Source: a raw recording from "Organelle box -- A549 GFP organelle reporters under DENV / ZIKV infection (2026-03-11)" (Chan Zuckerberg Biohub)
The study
Live A549 human lung adenocarcinoma cells, each well carrying one GFP-tagged organelle marker, were imaged in 3D every 6 h on a spinning-disk confocal in two uninfected wells, a Dengue-virus well and a Zika-virus well. With this marker there are 17 uninfected fields (wells A2, B2), 9 Dengue (C2) and 9 Zika (D2).

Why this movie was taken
It is one uninfected control field, well B2, for comparison with the infected wells; it was not chosen for what it shows. Left: GFP-tagged LAMP1, a lysosome marker, as a maximum projection that may not span the full cell depth. Right: label-free phase of the same field, one plane, reconstructed from brightfield. Both are grey; 0.353 µm per pixel. There are only 4 frames, at 0, 6, 12 and 18 h after the first; cells can move, divide or detach unseen between them. Filming began a few hours after virus was added to the infected wells. GFP is shown at gamma 0.7 with fixed contrast, and the brightest parts can saturate. Bleaching, drift and focus are uncorrected. No channel reports infection; machine-predicted nucleus and membrane channels are not shown.

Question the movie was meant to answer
Without virus, how do the LAMP1 signal (amount, distribution, differences between cells) and the cells' shape, number and position compare across 18 h, and does anything change?

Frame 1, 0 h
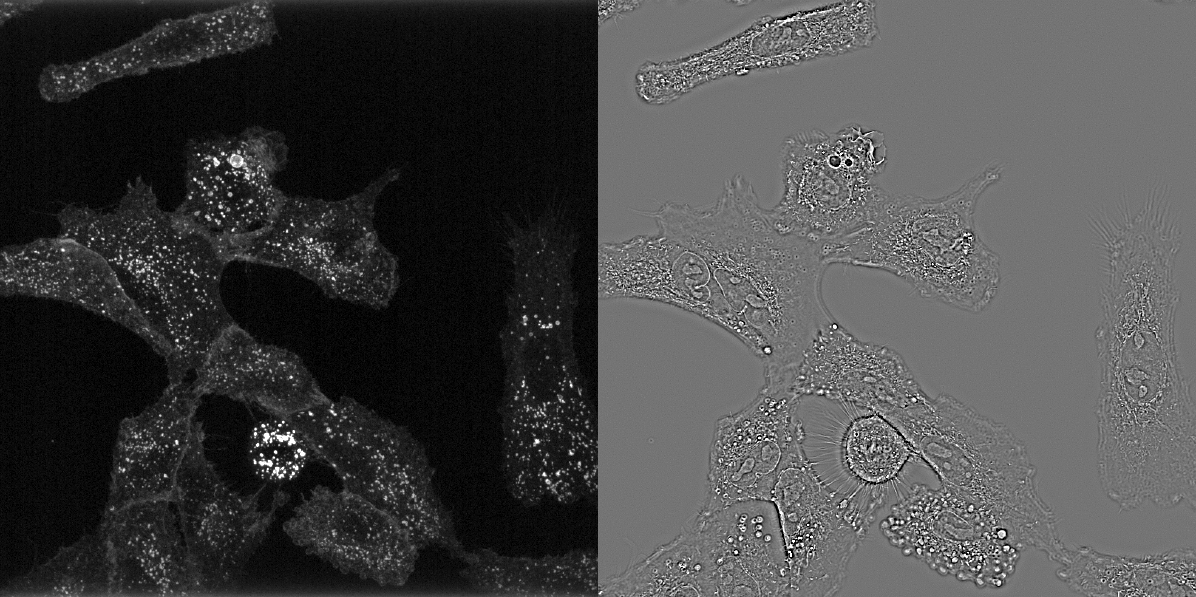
These are A549 lung adenocarcinoma cells carrying GFP-tagged LAMP1, a heavily glycosylated protein of the late endosome and lysosome membrane. Lysosomes receive cargo from endocytosis and autophagy, digest it with acid hydrolases, and travel on microtubules between the nucleus and the periphery. Some LAMP1 also reaches the plasma membrane, which probably explains the faint signal along cell edges and contacts. Flaviviruses enter through endosomes and remodel internal membranes, so this uninfected well shows how much the lysosomes and cells vary without virus.

The culture is sparse: most cells are flat and spread, joined in a loose chain around open substrate, with a few isolated. Their lysosomes are discrete puncta, clustered beside the nucleus in some cells and dispersed in others. The isolated elongated cell holds many toward one end, opposite a fringe of thin fibres, perhaps because it is polarised. The uppermost cell of the chain has larger vesicles, some with LAMP1 rings around a dark lumen, suggesting swollen endolysosomes.

One cell has rounded up on radiating retraction fibres, with lysosomes packed around a dark centre. It is probably in mitosis, although early detachment is possible. Its brightness may partly reflect rounding, which stacks more lysosomes in the projection, rather than more LAMP1.

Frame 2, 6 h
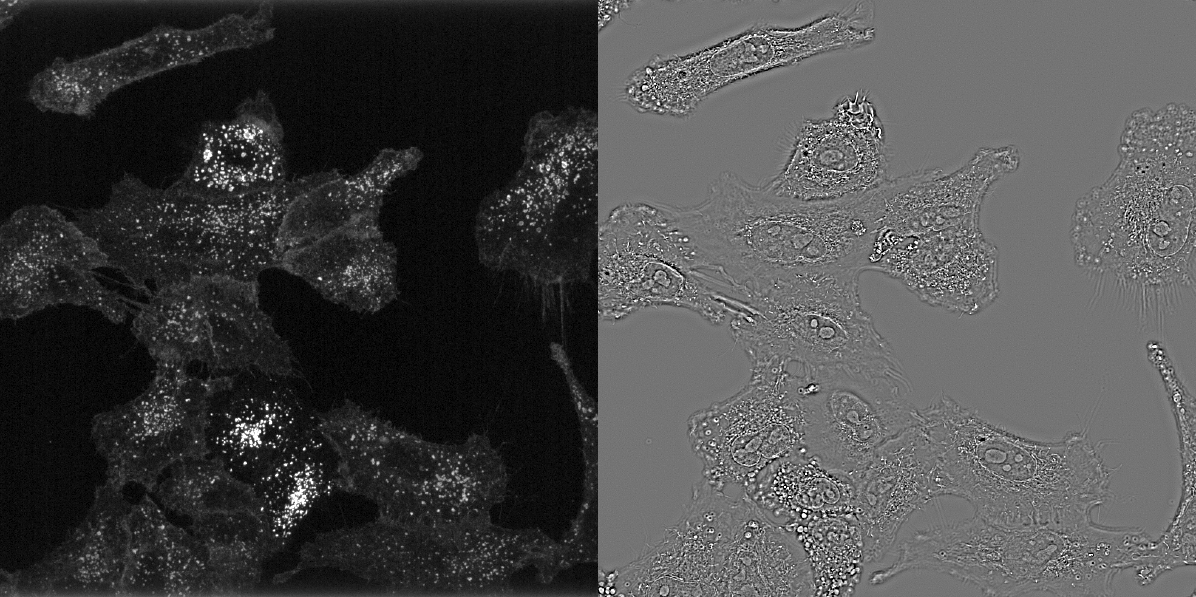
The rounded cell has most likely divided and its daughters have respread: where it stood, two flat neighbouring cells with interphase nuclei now each hold a dense, very bright LAMP1 cluster. This supports mitosis over detachment. Lysosomes do not form anew at division but are shared out with the cytoplasm, then usually regather near the centrosome, which would explain one cluster per daughter. Both stay far brighter than their neighbours although flat, so the earlier rounding explanation covers only part of the brightness: this lineage probably carries more lysosomal LAMP1-GFP.

The cell on the chain's free edge is replaced by two smaller adjoining cells, perhaps another division, though the event was missed.

The isolated cell's place is empty. A broad cell farther up trails fibres toward that spot, with lysosomes on the opposite side; if it is the same cell, it migrated away. A thin cell has also appeared nearby.

The uppermost chain cell keeps its enlarged bright vesicles, so that difference lasts for hours without virus.

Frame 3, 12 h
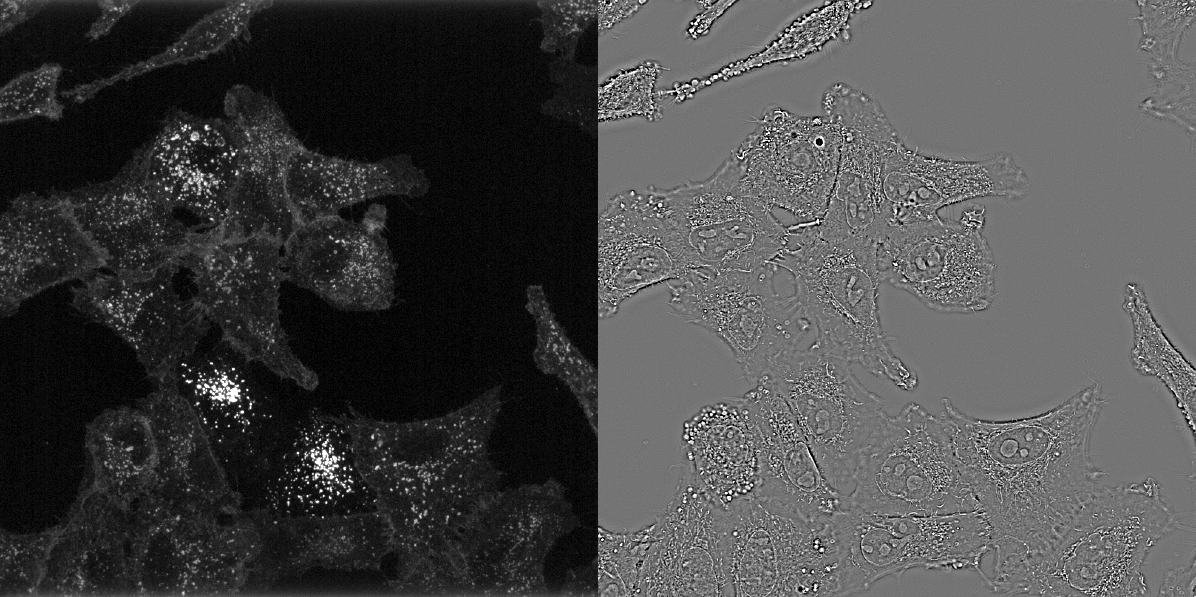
The culture keeps rearranging and probably growing, while the large differences in LAMP1 between cells widen. The two presumed daughters, still flat and in interphase, have moved apart, their lysosome clusters now about 44 µm from each other instead of 26 µm. Their bright LAMP1 signal has risen by about a fifth, a lower bound because it saturates, although bright vesicles elsewhere are dimmer than at 6 h; bleaching or focus alone would not raise one lineage. Around these clusters their cytoplasm and edges are darker than their neighbours'. In other cells newly made LAMP1 largely passes through the plasma membrane before lysosomes (PMC13193097), so dark edges suggest little dwells at the surface and their brightness more likely reflects retention or accumulation in lysosomes than expression alone, though autofluorescent lysosomal material cannot be excluded.

The uppermost cell has spread and shifted along the chain, and its vesicles, earlier arranged around the nucleus, now gather mainly on one side, probably by transport along microtubules.

The paired cells on the free edge are parting but still touch: a cleft crossed by a thin fibre has opened between them at the outer edge, and one extends a protrusion, as respreading daughters might. The chain's middle now holds more nuclei, from unseen divisions or cells moving in.

The broad isolated cell is gone from its place. It may have migrated, but six-hour gaps prevent tracking it.

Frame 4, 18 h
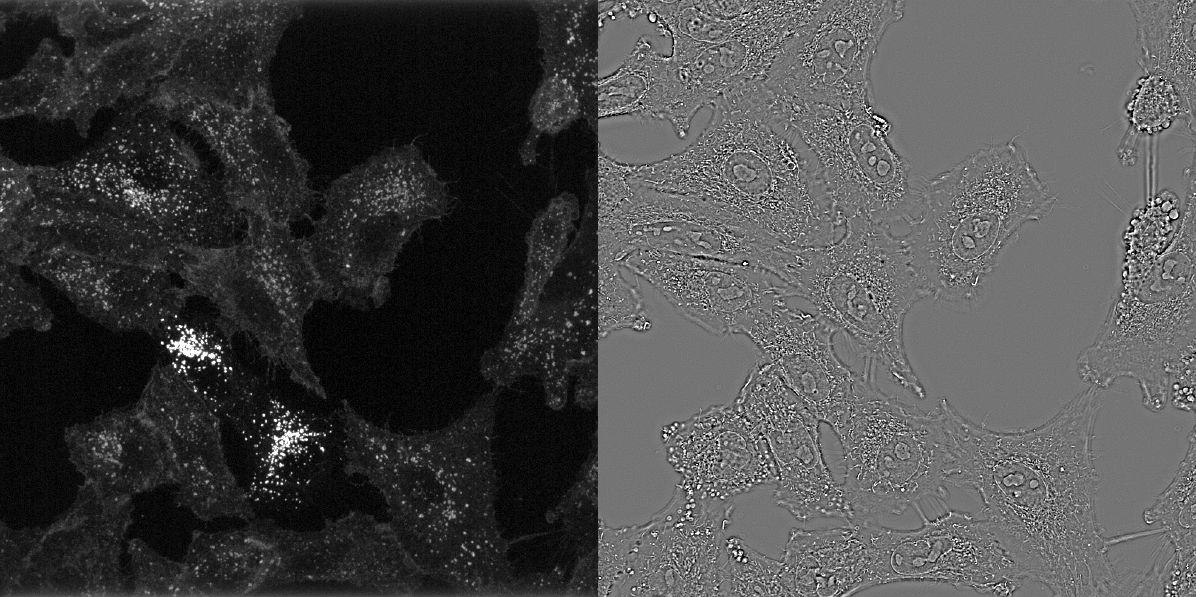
The culture keeps rearranging and covers more substrate, about 65% of the field against 56% at 12 h, with ordinary LAMP1 levels unchanged. Spread cells now join the top of the chain where thin, elongated cells lay, and more cells occupy the opposite edge, whereas gaps have opened among the lower cells. Migration, unseen division or both could produce this.

The bright lineage stands out further: both presumed daughters remain flat and in interphase, with brilliant lysosomes in dark cytoplasm. Their bright signal has risen again, by about a sixth, while bright vesicles elsewhere have dimmed, so these two cells now hold roughly two-thirds of the field's brightest LAMP1. In the lower daughter, lysosomes now form rows converging on one focus, as expected if they ride microtubules anchored near the centrosome.

Where the uppermost chain cell stood, a cell spread over about twice the area has lysosomes gathered beside its nucleus. It is probably the same cell, since it is still among the cells richest in LAMP1 outside the bright lineage and its summed vesicle signal is only about a tenth lower. Its vesicles are roughly 30% dimmer and few look swollen; flattening may have spread them out, with fission or membrane recycling also possible.

At the far edge, a rounded, blebbed cell is tethered by straight strands about 23 µm long to a second granular, partly rounded cell; these could be retraction fibres or a late division bridge, and early detachment is also possible. Without virus, then, lysosome size, position and brightness still vary widely between cells.

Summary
Lysosomes digest cargo from endocytosis and autophagy, and motors carry them along microtubules; LAMP1-GFP marks their membrane. In this uninfected A549 culture, cells kept spreading, moving and exchanging neighbours, and probably dividing, while most lysosomes stayed as modest puncta, dispersed or gathered beside the nucleus.

At 0 h one cell was round on retraction fibres, packed with very bright lysosomes. By 6 h two flat cells near its place held clusters of nearly equal signal, most simply explained as daughters inheriting its lysosomes. They had moved apart by 12 h and grew brighter to 18 h, when lysosomes in the lower one formed rows converging on one focus, consistent with microtubule transport. The uppermost chain cell carried swollen vesicles from 0 to 12 h; at 18 h a cell there, probably the same one, had spread to about twice the area and its lysosomes were dimmer and less swollen. Cells occupied new edge regions by 18 h, through migration, division or both.

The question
Partly answered. LAMP1 differs strongly between neighbours in all four frames. The typical level within cells was steady (median within about 5%), but outside the bright lineage the brightest vesicles dimmed by about 30%. The brightest signal also fell in two other uninfected fields, one from each well, so bleaching, flattening or dilution by growth could contribute. Against that trend the presumed daughters' bright signal rose by about 40% from 6 to 18 h, and their share of the field's bright LAMP1 from about 38% to 66%. Cell-covered area rose from about 47% to 65%, and visible nuclei from roughly 15 to 22 by eye, so cell number in the field rose, though cells crossing its edges leave division and arrival unresolved. Saturation, uncorrected bleaching and focus, and possibly incomplete depth make these LAMP1 values approximate. One field cannot define the uninfected range, but it shows that bright clusters or enlarged lysosomes in single cells need not indicate infection; a similar bright-cluster cell appears in the other uninfected well.

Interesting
1. The presumed daughters combine brilliant, brightening lysosomes with cytoplasm and edges darker than their neighbours' (6–18 h). This could mean lysosomal accumulation inherited through division and continuing after it, or autofluorescent storage material. The pattern is clear; lineage is likely and cause unknown. Frequent imaging, an empty-channel autofluorescence check and LAMP1 antibody staining would test it.

2. The uppermost cell's swollen LAMP1 vesicles lie near folded, refractile membrane (0 and 6 h), and at 0 h the larger of two phase vacuoles matches a LAMP1 ring about 4–5 µm across; the smaller has no clear ring. Macropinosomes fusing with lysosomes are possible, since KRAS-mutant A549 cells take up fluid strongly by macropinocytosis (PMC8771556); debris uptake is an alternative. Confidence is low: the paired edge cells at 6 h show similar folds without swollen vesicles. Fluorescent dextran uptake with and without the inhibitor EIPA would test it.

3. Some cells carry many large, round, refractile granules, especially near their margins, without bright LAMP1 lysosomes to match (clearest at 0 h, below the rounded cell). Several marginal ones there have a faint LAMP1-GFP outline continuous with the cell edge, so they are probably surface blebs; the inner ones could be lipid droplets or LAMP1-poor storage bodies. A neutral-lipid dye, a membrane dye and full-depth imaging would distinguish them.

